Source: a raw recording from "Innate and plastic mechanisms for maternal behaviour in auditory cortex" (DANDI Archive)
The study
Virgin female mice can learn to retrieve isolated pups while co-housed with a mother and litter. The authors imaged calcium in excitatory or inhibitory auditory cortex neurons while playing pure tones, recorded pup calls or calls morphed in tempo, to ask how much of the cortex's sensitivity to pup calls is innate and how experience and oxytocin shape it.

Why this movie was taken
It is one of many recordings, made across animals and stages (baseline, first retrieval, 24 h later). This one is the baseline of a pup-naive C57BL/6 virgin female, before co-housing, with pure tones in half-octave steps; sound times are not stored. In vivo two-photon imaging of a calcium indicator (not named in the file) in excitatory neurons; a cell brightens as calcium rises with firing. One grey panel, 232 frames at about 3.9 per second, 0 to 59.14 s, cut from raw frames 660-893 of 1628. Running mean of 3 frames (0.8 s), light smoothing, fixed contrast, gamma 0.7, enlarged 1.5-fold. No motion or bleaching correction; scale not recorded; view may be rotated or mirrored. Not chosen for what it shows; it may be uneventful.

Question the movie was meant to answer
Which excitatory neurons, if any, change in brightness while tones are played to a pup-naive female, and when?

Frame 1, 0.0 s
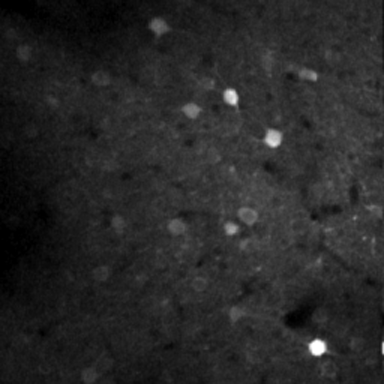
This is a thin optical slice through the auditory cortex of a living, pup-naive female, in which excitatory neurons, mostly pyramidal cells, carry a calcium indicator. Tone information reaches these cells from the auditory thalamus and from neighbouring cortical neurons. When a cell fires, voltage-gated channels admit calcium, so its soma should brighten within a fraction of a second and fade over roughly a second or more. In other auditory cortex recordings such responses are sparse, variable and frequency-selective; this baseline asks which cells respond before any maternal experience.

At the start, most labelled neurons are dim, consistent with low firing. Several are faint rings, as expected when indicator fills the cytoplasm but is kept out of the nucleus. A few somata are much brighter and filled through, including one saturated cell beside a large dark gap. A single frame cannot separate recent firing from high resting calcium or heavy expression with indicator in the nucleus, and I suspect the latter for these; lasting brightness would support it. Some cells show proximal dendrites, and the haze between them is neuropil, the mesh of dendrites and axons. Dark, unlabelled gaps are probably blood vessels, with smaller ones perhaps unlabelled cell bodies. No response can be judged yet.

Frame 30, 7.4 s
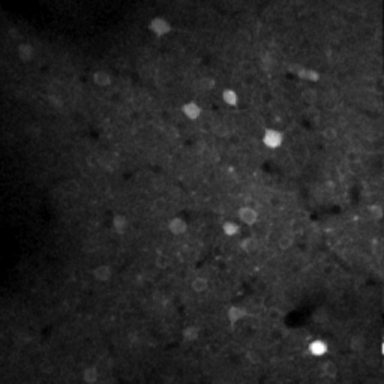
Different neurons are probably firing in brief, staggered bursts. The teardrop-shaped neuron in the upper group is brightest near 1.3 s, when its processes also show, and has dimmed by 3.6 s. Its polygonal neighbour then brightens, with several dendrites standing out, and stays somewhat raised. Near 4.9 s a previously inconspicuous ring-shaped cell, beside the ring-and-small-soma pair, lights up and fades to a faint outline. By 6.1 s the triangular neuron near the large dark gap and a barely visible neighbour brighten together with their dendrites, then partly fade by 7.4 s.

Soma and dendrites brightening together fits spikes spreading back into dendrites and opening calcium channels there. Nearby cells stay steady, so a focus shift alone is unlikely, though small tissue movements could reveal some processes. Without tone times, evoked and spontaneous firing cannot be separated.

The teardrop cell's initial brightness was partly transient activity, so my heavy-expression suspicion does not fully explain it; the saturated cell remains clipped and uninformative.

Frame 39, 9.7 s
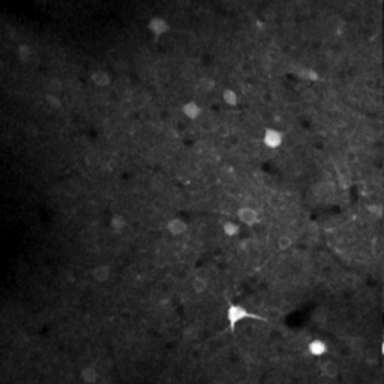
The triangular neuron near the large dark gap probably fires a second, stronger burst. Its calcium decays until about 8.2-8.7 s, climbs from 9.0 s and is near saturation at 9.7 s, with its thick processes lit. Such a large rise suggests several spikes close together, whose calcium adds up before pumps clear it, though frame averaging blurs the onset. No nearby soma brightens comparably, so this burst looks more cell-specific than the earlier paired one.

The polygonal neuron shows dendrites again around 8.2-8.7 s and then fades slightly, a smaller event, while the teardrop cell keeps dimming. Thin branched processes appear at 8.2 s and another stretch beside a vessel from 8.7 s, without a matching bright soma. These may be dendrites of active cells outside this plane, but slight tissue movement could also reveal them.

Two bursts within a few seconds would fit repeated tones or spontaneous firing equally well.

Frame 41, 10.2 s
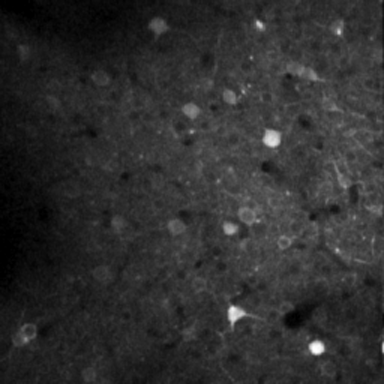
Many neurons and their processes probably fire together between 9.7 and 10.2 s. The two small somata at the tissue's upper edge brighten about fourfold, two touching ring-shaped neurons near the far edge of the dim region emerge severalfold above their surroundings, and the elongated cell's second lobe nearly doubles. The neuropil brightens by about a third, mostly around the better-labelled cells, and fine dendrites and bright puncta stand out in it. Such a broad rise fits shared synaptic drive reaching many axons and dendrites at once, from a tone or from a spontaneous network event.

Tissue movement is a weaker explanation. The cells shift sideways by less than a tenth of a soma's width, and the ring-and-small-soma pair keeps nearly the same brightness, though a small change of depth cannot be excluded.

The ring-shaped cell that lit up near 4.9 s doubles again, about 5 s after its first event, so it may be following a repeated input. The triangular neuron dims from its own, slightly earlier burst, which suits calcium clearance.

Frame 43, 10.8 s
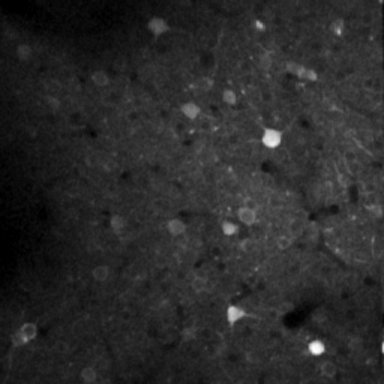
The shared burst is now ending, and calcium is probably being cleared from its participants at different rates. The small ring-shaped cell near the ring-and-small-soma pair and the neuropil lose about half of their extra brightness within roughly 0.5 s. The touching ring-shaped pair takes slightly longer, and the two small upper somata are still bright at 10.8 s. The elongated cell's fine process and the dendrite beside the vessel weaken too, as expected of thin compartments. Faint rounded cells in the upper tissue stand out again as the haze around them falls. A slight sideways shift persists, but it hardly changes while these signals fall, so movement explains little of the decline.

The polygonal neuron probably begins another burst. Its soma brightens from about 10.5 s and thin dendrites show on several sides by 10.8 s, while most other signals fall, which suits back-propagating spikes better than refocusing. The triangular neuron keeps dimming while its main process stays visible, so calcium clearance explains at least part of its decline.

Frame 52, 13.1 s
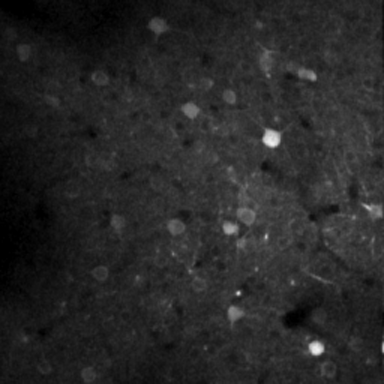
A new group of neurons and dendrites probably becomes active near 12.3-12.8 s, as the earlier activity decays. The neuron beside the elongated cell brightens with its branching processes by 12.3 s. By 12.8 s, the cell at the tissue edge near the vessels shows a bright process, and a dendrite segment and several puncta light up above the large dark gap. Vessel outlines and most somata stay steady through this step, so local calcium entry explains it better than a large plane shift. The isolated segments and puncta probably belong to neurons whose somata lie outside this plane. A shared tone or a spontaneous network event could recruit them together.

Before this, the polygonal neuron completes its burst, peaking near 11.3 s with dendrites on several sides. The touching ring-shaped pair, the two small upper somata and the triangular neuron fade smoothly, as calcium clearance predicts; the triangular cell's signal falls with a time constant of about a second. The round neuron beside the large dark gap has also dropped out of saturation and keeps fading, far more slowly. Its early brightness was therefore partly the tail of a burst from before the clip, not only a constant property of the cell.

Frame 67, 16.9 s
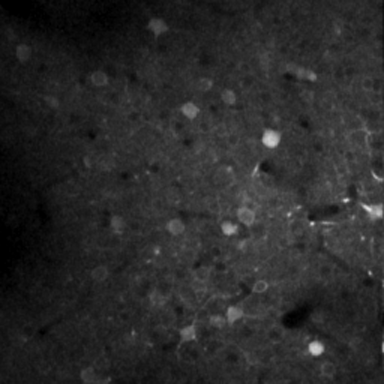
Two separate events follow as the 12.3-12.8 s activity decays. Near 15.4 s the two small upper somata brighten again, one more than threefold, with weaker rises in the touching ring-shaped pair, the ring cell that lit up at 4.9 s, and the neuropil. These cells rose at about 5.1 and 10.2 s too, so they are being driven at intervals close to 5.1 s. Spontaneous firing would rarely keep such time, so a repeated sound is a good candidate, although sound times are not stored. Much the same tissue position is sampled each time, which makes movement a poor explanation.

A partly different group fires between 16.4 and 16.9 s. Short processes beside the vessels, weakly bright near 14.3 s and dim at 15.6 s, return strongly with the tissue-edge neuron and its process. By 16.9 s, a ring-shaped cell and an angular neuron with dendrites emerge on either side of the triangular neuron, which itself stays nearly steady. Vessel outlines change little in this step, favouring calcium entry. The tissue-edge neuron's second brightening suggests repeated recruitment. The polygonal neuron meanwhile dims slightly and loses its visible dendrites.

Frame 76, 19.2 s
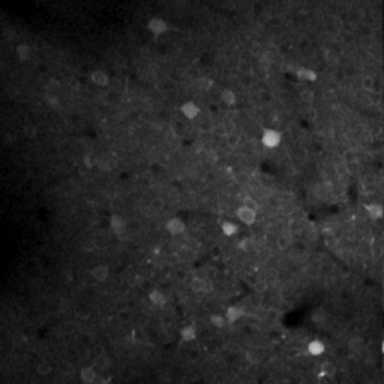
The tissue probably shifts briefly while the activity begun near 16.4 s peaks, so the 17.4 s brightening is partly firing and partly movement. The ring-shaped cell and the angular neuron with its dendrites are brightest at 17.4-17.7 s. An angular soma with thin processes emerges to one side, and a compact spot lights up sharply. In the same frames, vessel gaps change outline, the triangular neuron is slightly displaced and small bright structures look smeared; by 18.4 s most outlines are restored.

The decay is better evidence for calcium. From 18.4 to 19.2 s the vessel gaps stay steady while the ring-shaped cell fades almost away and the angular neuron and emergent soma dim more gradually, as expected when pumps clear calcium after a burst. The processes beside the vessels also fade, though their loss by 18.4 s coincides with the shift. Near 18.9 s a small bright process, probably a dendrite, appears beside a dim ring-shaped cell beyond the large dark gap, perhaps a separate local event.

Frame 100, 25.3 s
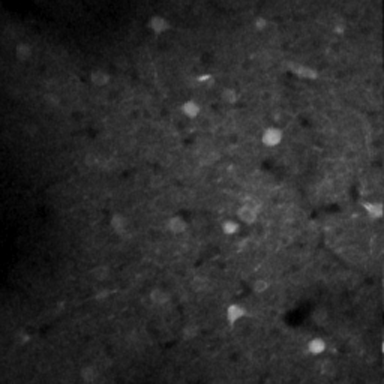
The diamond-shaped neuron, the neighbour of the teardrop cell, fires a clear burst, followed by a separate, smaller neuron. Its soma doubles by 20.0 s, stays bright through 21.2 s with dendrites showing on several sides, then loses them and dims gradually through 25.3 s. The polygonal neuron does not change with it. Vessel outlines barely move through the rise, so calcium entry and clearance explain it well. The ring-shaped cell between the ring-and-small-soma pair and the large dark gap, which fired near 17 s, is back by 22.3 s, brightest near 23 s and faint by 25.3 s. Its steady surroundings during the rise favour a second burst. The bright process noted at 18.9 s is gone by 20.2 s. Near 20.5 s, one interval of about 5.1 s after the last rise of the small upper somata, those cells stay dark, as they would if that sound lay outside their preferred range.

Between 24.3 and 25.3 s the tissue begins to drift slightly, yet some cells probably also fire. The two small upper somata and the neuropil brighten from 25.1 s, two intervals after 15 s, so the timing is kept. The triangular neuron brightens by about 70 per cent and the tissue-edge neuron nearly doubles, which is probably firing. The bright sliver among the upper cells is ambiguous.

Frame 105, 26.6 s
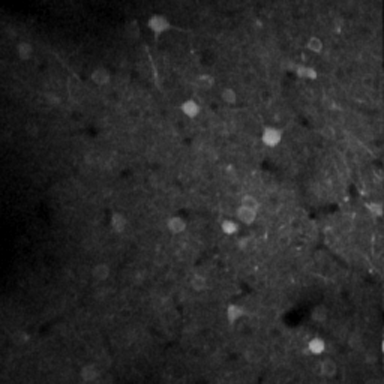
Shared activity peaks and fades, and several other neurons and dendrites then become active. The two small upper somata and the neuropil are brightest near 25.6 s, about 15.4 s after their strong rise at 10.2 s, which is three of the 5.1 s intervals. The somata have lost much of that signal by 26.6 s, as calcium clearance predicts. The tissue is also slightly displaced from its earlier position, so the sharper ring pair and the elongated cell's changing lobes may partly reflect where the cells are cut. The triangular neuron dims after its own rise.

Dendrites and puncta beside the vessels brighten from 25.9 s, are strongest near 26.1-26.4 s and weaken by 26.6 s; their onset overlaps the displacement, so their cause is mixed. A ring-shaped cell above the elongated cell is absent at 26.1 s, faint at 26.4 s and distinct at 26.6 s, while nearby vessel gaps and somata stay nearly steady. The neuron bordering the dark upper region brightens by more than half and shows a thin process, and a separate dendrite emerges below it. Both cells are good candidates for firing.

The bright sliver fades smoothly to expose a dim ring-shaped soma, consistent with calcium clearance or a process leaving the plane.

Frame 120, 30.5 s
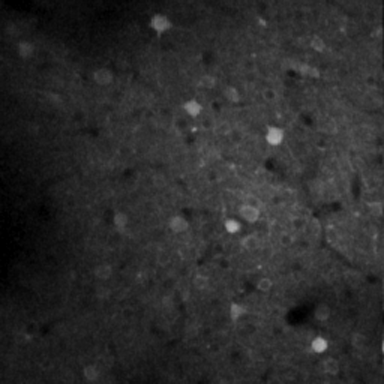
The tissue drifts out of its earlier plane after 27.1 s and comes back only partly, and a shared rise of activity begins at the end. By 28.7 s the dendrites and puncta have mostly faded, the ring pair has blurred and the triangular neuron is dim. Calcium clearance may contribute, but loss of detail at so many sites favours movement. The ring-shaped cell above the elongated cell vanishes in this phase and returns by 29.7 s as the triangular neuron recovers, so my firing interpretation at 26.6 s is now weaker. The neuron bordering the dark upper region brightens further to about 27.9 s even as the rest blurs, which better fits firing.

By 30.5 s the neuropil around the ring pair is brighter and the two small upper somata are rising, about 5.1 s after their last response. Small dark discs, probably unlabelled or weakly labelled somata, stand out against the brighter axons and dendrites. The kept timing makes shared synaptic drive more likely than another new plane, though the tissue is still displaced. A small ring-shaped cell beside the triangular neuron, dim at 29.7 s, is distinct at 30.5 s; it lies where the cell seen near 17 and 23 s lay and is probably a repeat responder. The polygonal soma stays nearly steady, with no clear new burst.

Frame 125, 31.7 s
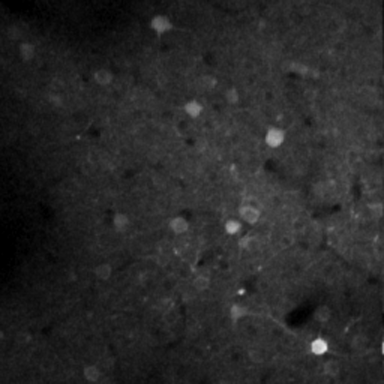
Calcium is probably being cleared after the shared rise at 30.7 s, and the bright round neuron beside the large dark gap begins to fire. The two small upper somata, the ring-shaped cell beside the triangular neuron and the neuropil peak near 30.7 s and fall over about a second, close to their decay after earlier responses. The small dark discs lose contrast as the haze around them dims. The tissue is also creeping back from its displacement, so some of the blurring at vessel edges is movement.

The round neuron stays nearly steady until 31.2 s, then brightens to 31.7 s as thin processes appear around it. One runs toward the triangular neuron, whose soma does not brighten, so it may be the round cell's dendrite. Spikes spreading into dendrites would fit this well, since the soma and its processes rise together while neighbouring cells fade.

A compact spot near the triangular neuron brightens from 31.0 s, and an L-shaped process by the vessels appears at 30.7 s and fades by 31.7 s; both could be active dendrites or sections through passing ones.

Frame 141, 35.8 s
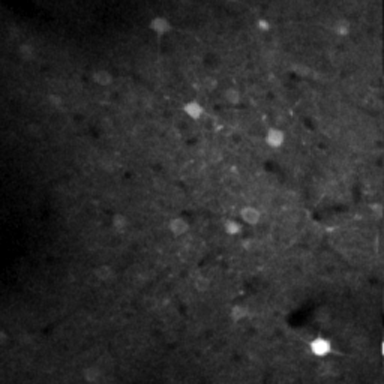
Two neurons fire strongly at about the same time. The bright round neuron beside the large dark gap saturates by 32.5 s, with several dendrites lit. Its thick process tapers toward the triangular neuron, whose soma stays dim, so the process belongs to the round cell. The diamond-shaped neuron that fired near 20 s brightens by about 80 per cent to 33.0 s with a long dendrite, and the polygonal neuron rises slightly. Vessel outlines stay largely steady from 32.5 to 35.1 s as these dendrites fade over 2-3 s, which suits back-propagating spikes followed by calcium clearance and makes simple recentring at 31.7 s unlikely. A shared tone or spontaneous network drive could recruit both.

The round soma stays clipped while its dendrites dim, so its decay cannot be timed. Its change shows that heavy expression alone does not account for its brightness.

Puncta near the diamond-shaped neuron appear by 34.6 s and strengthen by 35.1 s, perhaps active dendrites from outside this plane. By 35.8 s the two small upper somata have more than doubled, again about 5.1 s after their previous response, with a smaller neuropil rise. The tissue jerks sideways by about a tenth of a soma at the same moment, so movement is mixed in, perhaps itself a reaction to a sound.

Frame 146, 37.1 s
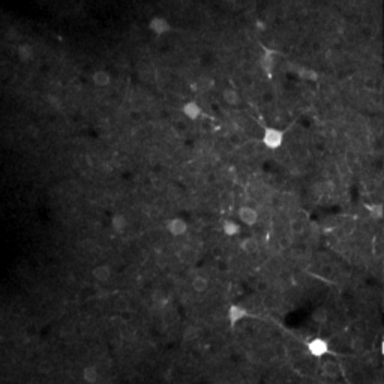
The polygonal neuron fires a clear burst with several other cells, while the brain shifts back from its brief displacement. The polygonal cell's cytoplasm is bright around a dimmer nucleus by 36.6 s, its soma gains about 65 per cent, and its three radiating dendrites strengthen to 37.1 s while vessel outlines change little. The nearby diamond-shaped cell stays nearly steady, which argues against refocusing. The neuron beside the elongated cell brightens strongly with its branching processes.

The two small upper somata fade from 36.1 s, as calcium clearance would predict after their response, though the returning plane also sharpens ring-shaped cells, small dark discs and fine processes by 36.6 s. The triangular soma also brightens by 36.6 s, with a thick process tapering away from it toward the round neuron. I assigned that process to the round cell too firmly; dendrites of both may overlap there.

The curved process by the vessels peaks near 36.4 s and fades as the tissue-edge neuron and a straight dendrite brighten. This staggered order could be separate firing or the last of the movement.

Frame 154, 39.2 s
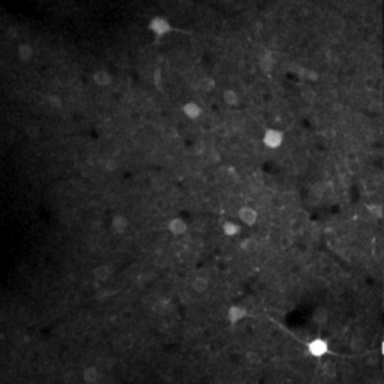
Calcium is probably being cleared from the cells active near 37 s, while a neuron bordering the dark upper region becomes active. The polygonal neuron's dendrites fade first, from 37.4 s, and its soma dims more slowly. This order fits dendrites clearing calcium faster because of their large surface for their volume. The puncta beside the diamond-shaped neuron, the branched cell above, the straight dendrite and the tissue-edge neuron fade too.

The bordering neuron brightens from 38.1 s and shows a thin process by 38.4 s, as a separate process emerges below it. Nearby somata barely change, which favours firing. A similar pairing appeared at 26.6 s, so this may be repeat recruitment, or the same plane returning.

Some drift is likely: the vessel gap divides, the polygonal soma loses its dim nuclear centre, and the ring-shaped cell below the round neuron fades. Clearance therefore cannot explain all the loss. The triangular soma dims while the segment of process nearest the round cell stays visible, consistent with that segment being the round cell's dendrite.

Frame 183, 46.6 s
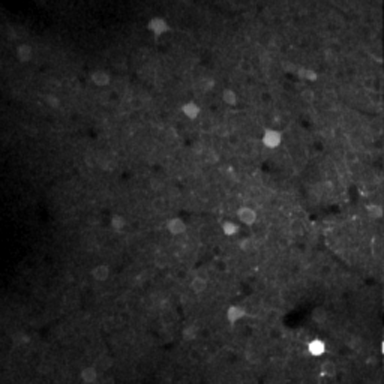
The bright round neuron is probably recovering from another burst. Its dendrites, visible again at 39.2 s after fading by 35.1 s, dim on both sides by 40.5 s and are almost gone by 41.7 s. The large vessel gap changes little, so calcium clearance explains this better than a large plane shift. The neuron bordering the dark region and the process below it also fade by 43.0 s.

New activity is sparse. Near 41.0 s, when another shared response would have been due on the earlier 5.1 s spacing, the small upper somata and neuropil stay flat. A short process by the vessels is bright at 40.5 s and gone by 41.7 s, probably a brief dendritic event. At the next due time, near 46 s, only a small set responds. The triangular neuron brightens by about 70 per cent with its own process, peaking near 45.8 s, while the long segment does not return, strengthening its assignment to the round cell. The ring-shaped cell between the ring pair and the triangular neuron, the one that fired near 17 and 23 s, lights up from 45.3 s and fades by 46.6 s, and dendrites beside the vessels brighten too. Neurons tuned to different tones would behave in this way, but so would chance firing.

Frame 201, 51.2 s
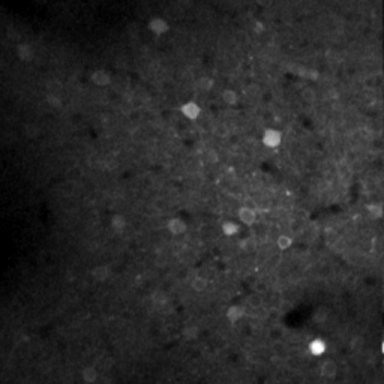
The polygonal neuron probably fires another burst, followed by brief activity in other cells. Its soma brightens by 47.4 s and is brightest near 48 s, with processes on both sides. These fade by 48.9 s while the soma dims more slowly, again fitting back-propagating spikes followed by faster dendritic clearance. Vessel gaps barely change during the rise. The ring-shaped cell seen at 45.3 s lights up again near 47.6 s, and two angular neurons of the lower group, first lit clearly near 17 s, brighten together to 48.9-49.2 s.

Near 48.1 s a long thin dendrite also lights up beside the neuron bordering the dark upper region and is gone by 49.7 s. Short processes by the vessels brighten from 48.1 to 48.9 s and vanish by 49.7 s, probably more activity at a site seen repeatedly before.

At 51.2 s the ring-shaped cell beside the ring-and-small-soma pair doubles as the diamond-shaped neuron starts to brighten. It is the cell that fired at 4.9 s and again at 10.2 s. One small upper soma doubles with it, the other gains a third, and the neuropil rises by about a tenth, on the 5.1 s spacing of earlier responses. The tissue shifts only slightly, so movement is a minor contributor.

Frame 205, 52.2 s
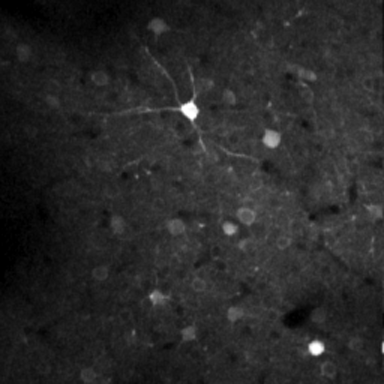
The diamond-shaped neuron fires the clearest burst so far. Its soma climbs to near saturation between 51.2 and 52.0 s, and dendrites on several sides strengthen with it from 51.5 s and stay bright at 52.2 s. The nearby polygonal neuron hardly changes, so back-propagating spikes whose calcium adds up explain this far better than refocusing. A curved segment beyond its lower dendrite brightens on the same schedule and is probably a branch that leaves the plane and re-enters it. This supports the firing suspected at 51.2 s.

An angular neuron in the lower group also brightens from 51.5 s with short processes, more than doubling, and a smaller neighbour follows more weakly. Shared input could recruit them. A slight shift may add a little, as the elongated cell regains its lobes.

The small ring-shaped cell fades within about a second, much as it did after its first event near 5 s, so its appearance at 51.2 s was probably a real response. The diamond-shaped and angular neurons also rose just after that earlier event, though more weakly. The same input may therefore have come twice, about 46 s apart.

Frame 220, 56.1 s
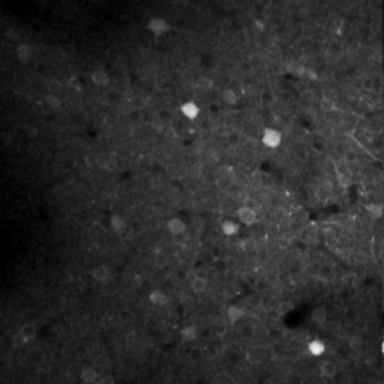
The polygonal neuron fires about a second after the diamond-shaped one, so the two bursts are staggered. Its soma brightens from 52.7 s as several short dendrites appear, peaks near 53.5 s and then dims, while the vessel gaps beside it stay steady. The diamond-shaped neuron meanwhile loses nearly all its dendritic signal by 53.5-54.3 s, but its soma fades only gradually and is still bright at 56.1 s. That again fits fast dendritic and slower somatic calcium clearance.

Part of the lower group active near 17 s fires again. A faint soma touching the triangular neuron more than doubles by 54.3 s, a compact spot lights up sharply with it, and the two angular neurons rise again. The triangular neuron itself gains little. Recruitment of the same cells twice suggests shared input. A forked process beside a ring-shaped upper cell appears by 53.5 s, is strongest near 54.0-54.3 s and fades, probably a local dendritic event.

At 56.1 s the neuropil, straight processes and puncta among the vessels, the two small upper somata and the elongated cell's second lobe all brighten, about 5.1 s after the response at 51.2 s. Some tissue shift accompanies this, but the timing and the recurring cells favour another shared response.

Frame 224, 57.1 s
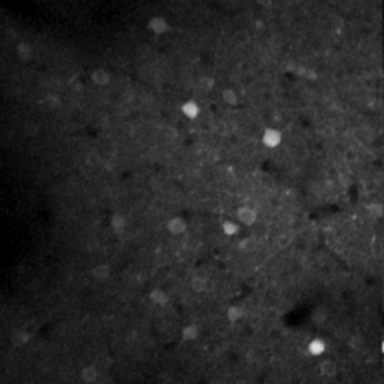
The shared response peaks near 56.3 s and calcium is then cleared. The two small upper somata and the neuropil are brightest at 56.3 s, and the touching ring-shaped pair seen near 10 s reaches almost three times its baseline at about 56.6 s. All have lost about half of that gain by 57.1 s, and the straight processes among the vessels are mostly gone. Nearly the same cells and dendrites were recruited at 10.2 s, about 46 s or nine of the 5.1 s intervals earlier. If the mouse hears a fixed list of tones that starts again after nine, the same tone would return now, but that is a guess.

The brain also moves a little. The ring beside the small bright soma loses its dim centre and the triangular neuron becomes rounder. Because the indicator is largely kept out of the nucleus, a section slipping toward a cell's top or bottom would turn a ring into a disc, so movement may add to the fading.

The small ring-shaped cell between the ring pair and the triangular neuron is visible at 56.3-56.8 s and gone by 57.1 s. It probably also lit up with the shared response at 30.5 s, so it may be a weak repeat responder. The polygonal and diamond-shaped somata stay bright without a new burst.

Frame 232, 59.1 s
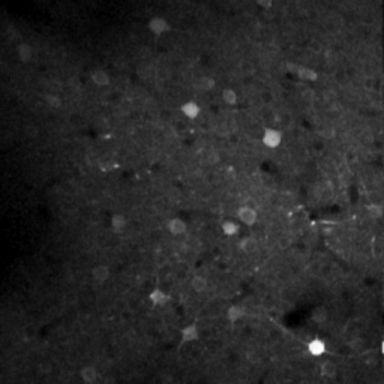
Several neurons probably begin firing together as the clip ends, after a quiet second of dimming and slight drift. Two lower-group neurons, the angular cell and its neighbour, fade nearly to background by 58.1-58.4 s, then reappear by 58.9 s with pointed outlines and dendrites. Vessel gaps also change between 58.4 and 58.9 s, so a returning plane contributes, but both cells exceed their brightness at 57.1 s, which favours added calcium entry. This pair also brightened near 51.5 s, so it may share input.

The round neuron is the firmer case. From 58.9 to 59.1 s its soma and dendrites brighten while the large gap stays steady, fitting back-propagating spikes. The triangular soma does not brighten, again assigning the long process to the round cell.

Puncta and a straight process by the vessels light up by 58.9 s, and scattered puncta far from them strengthen by 59.1 s, probably dendrites of cells outside the plane. Shared drive is plausible, but without tone times a sound response cannot be claimed.

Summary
Excitatory neurons in auditory cortex combine thalamic and local cortical input. When they spike, voltage-gated channels admit calcium, which pumps then clear. In this naive female, most labelled somata stayed dim, and two kinds of activity stood out. One was a shared response on a clock: two small upper somata and the surrounding neuropil rose at about 5.1, 10.2, 15.4, 25.6, 30.7, 35.8, 51.2 and 56.3 s, always a multiple of 5.1 s apart, and halved within about 0.5-1 s. Two touching ring-shaped cells and the ring beside the ring-and-small-soma pair joined at many of these times. The other was separate bursts. The teardrop neuron was active at the start. The triangular neuron peaked near 6.4, 9.7, 25.3, 36.9 and 45.8 s, the polygonal near 4.1, 8.4, 11.3, 37.1, 48 and 53.3 s, and the diamond-shaped near 20-21, 33.0 and 52.2 s. The round neuron faded from an earlier burst, fired near 32.5 s, probably again before 40 s, and at 58.9-59.1 s. Dendrites brightened with their somata, as expected of back-propagating spikes, and usually dimmed first. The tissue drifted at 24-32 s and shifted briefly near 17.4, 35.8 and 56 s, so some fine changes there are movement.

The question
The movie answers this in large part. It shows which neurons changed: the two small upper somata, the touching ring pair and the ring cell on the clock, and the teardrop, triangular, polygonal, round and diamond-shaped cells in bursts, with a lower group near 17, 49, 52, 54 and 59 s. Onsets of the upper somata fall within one frame of a 5.12 s grid, which spontaneous firing would hardly produce. They are therefore probably responses to regularly presented tones. The grid times near 20.5 and 41 s gave no shared response and 46 s only a weak one, as expected if some tones lie outside these cells' preferred range. Sound times are missing, so no frequency can be assigned, and a small sound-triggered movement could add to the signal. Most bursts of the polygonal, diamond-shaped and round cells did not keep the grid and may be spontaneous or variable responses. In other mice, repeats of one sound recruit differing, sparse ensembles (PMC12685297).

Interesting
1. The activity pattern resembled itself best after 46.1 s, nine grid steps: the ring cell, diamond-shaped and angular neurons at 5-6 and 51-52 s, and the touching pair with the neuropil at 10.2 and 56.3 s. A list of nine tones repeated in order would do this. Confidence is low to moderate, because the clip holds only two such pairs. The full recording, aligned to the tone list, would test it.

2. Dendrites and puncta beside the vessels lit up repeatedly, near 14-17, 26, 40.5, 46, 48 and 59 s, often without a matching bright soma. They could be branches of active neurons outside the plane, or local dendritic events. I am fairly sure the site recurs, but unsure of its cause. Fast volumetric imaging with sparse labelling could trace the parent cells.

3. The round neuron lost its early signal with a time constant of about 7 s, against about 1 s for the triangular neuron. It looked filled through, so indicator in its nucleus could slow its signal, or it kept firing. Long-expressed indicator does fill the nucleus in some cortical neurons and can distort their calcium signals (PMC9699699). Confidence is low. A nuclear marker and targeted electrical recording would separate these.

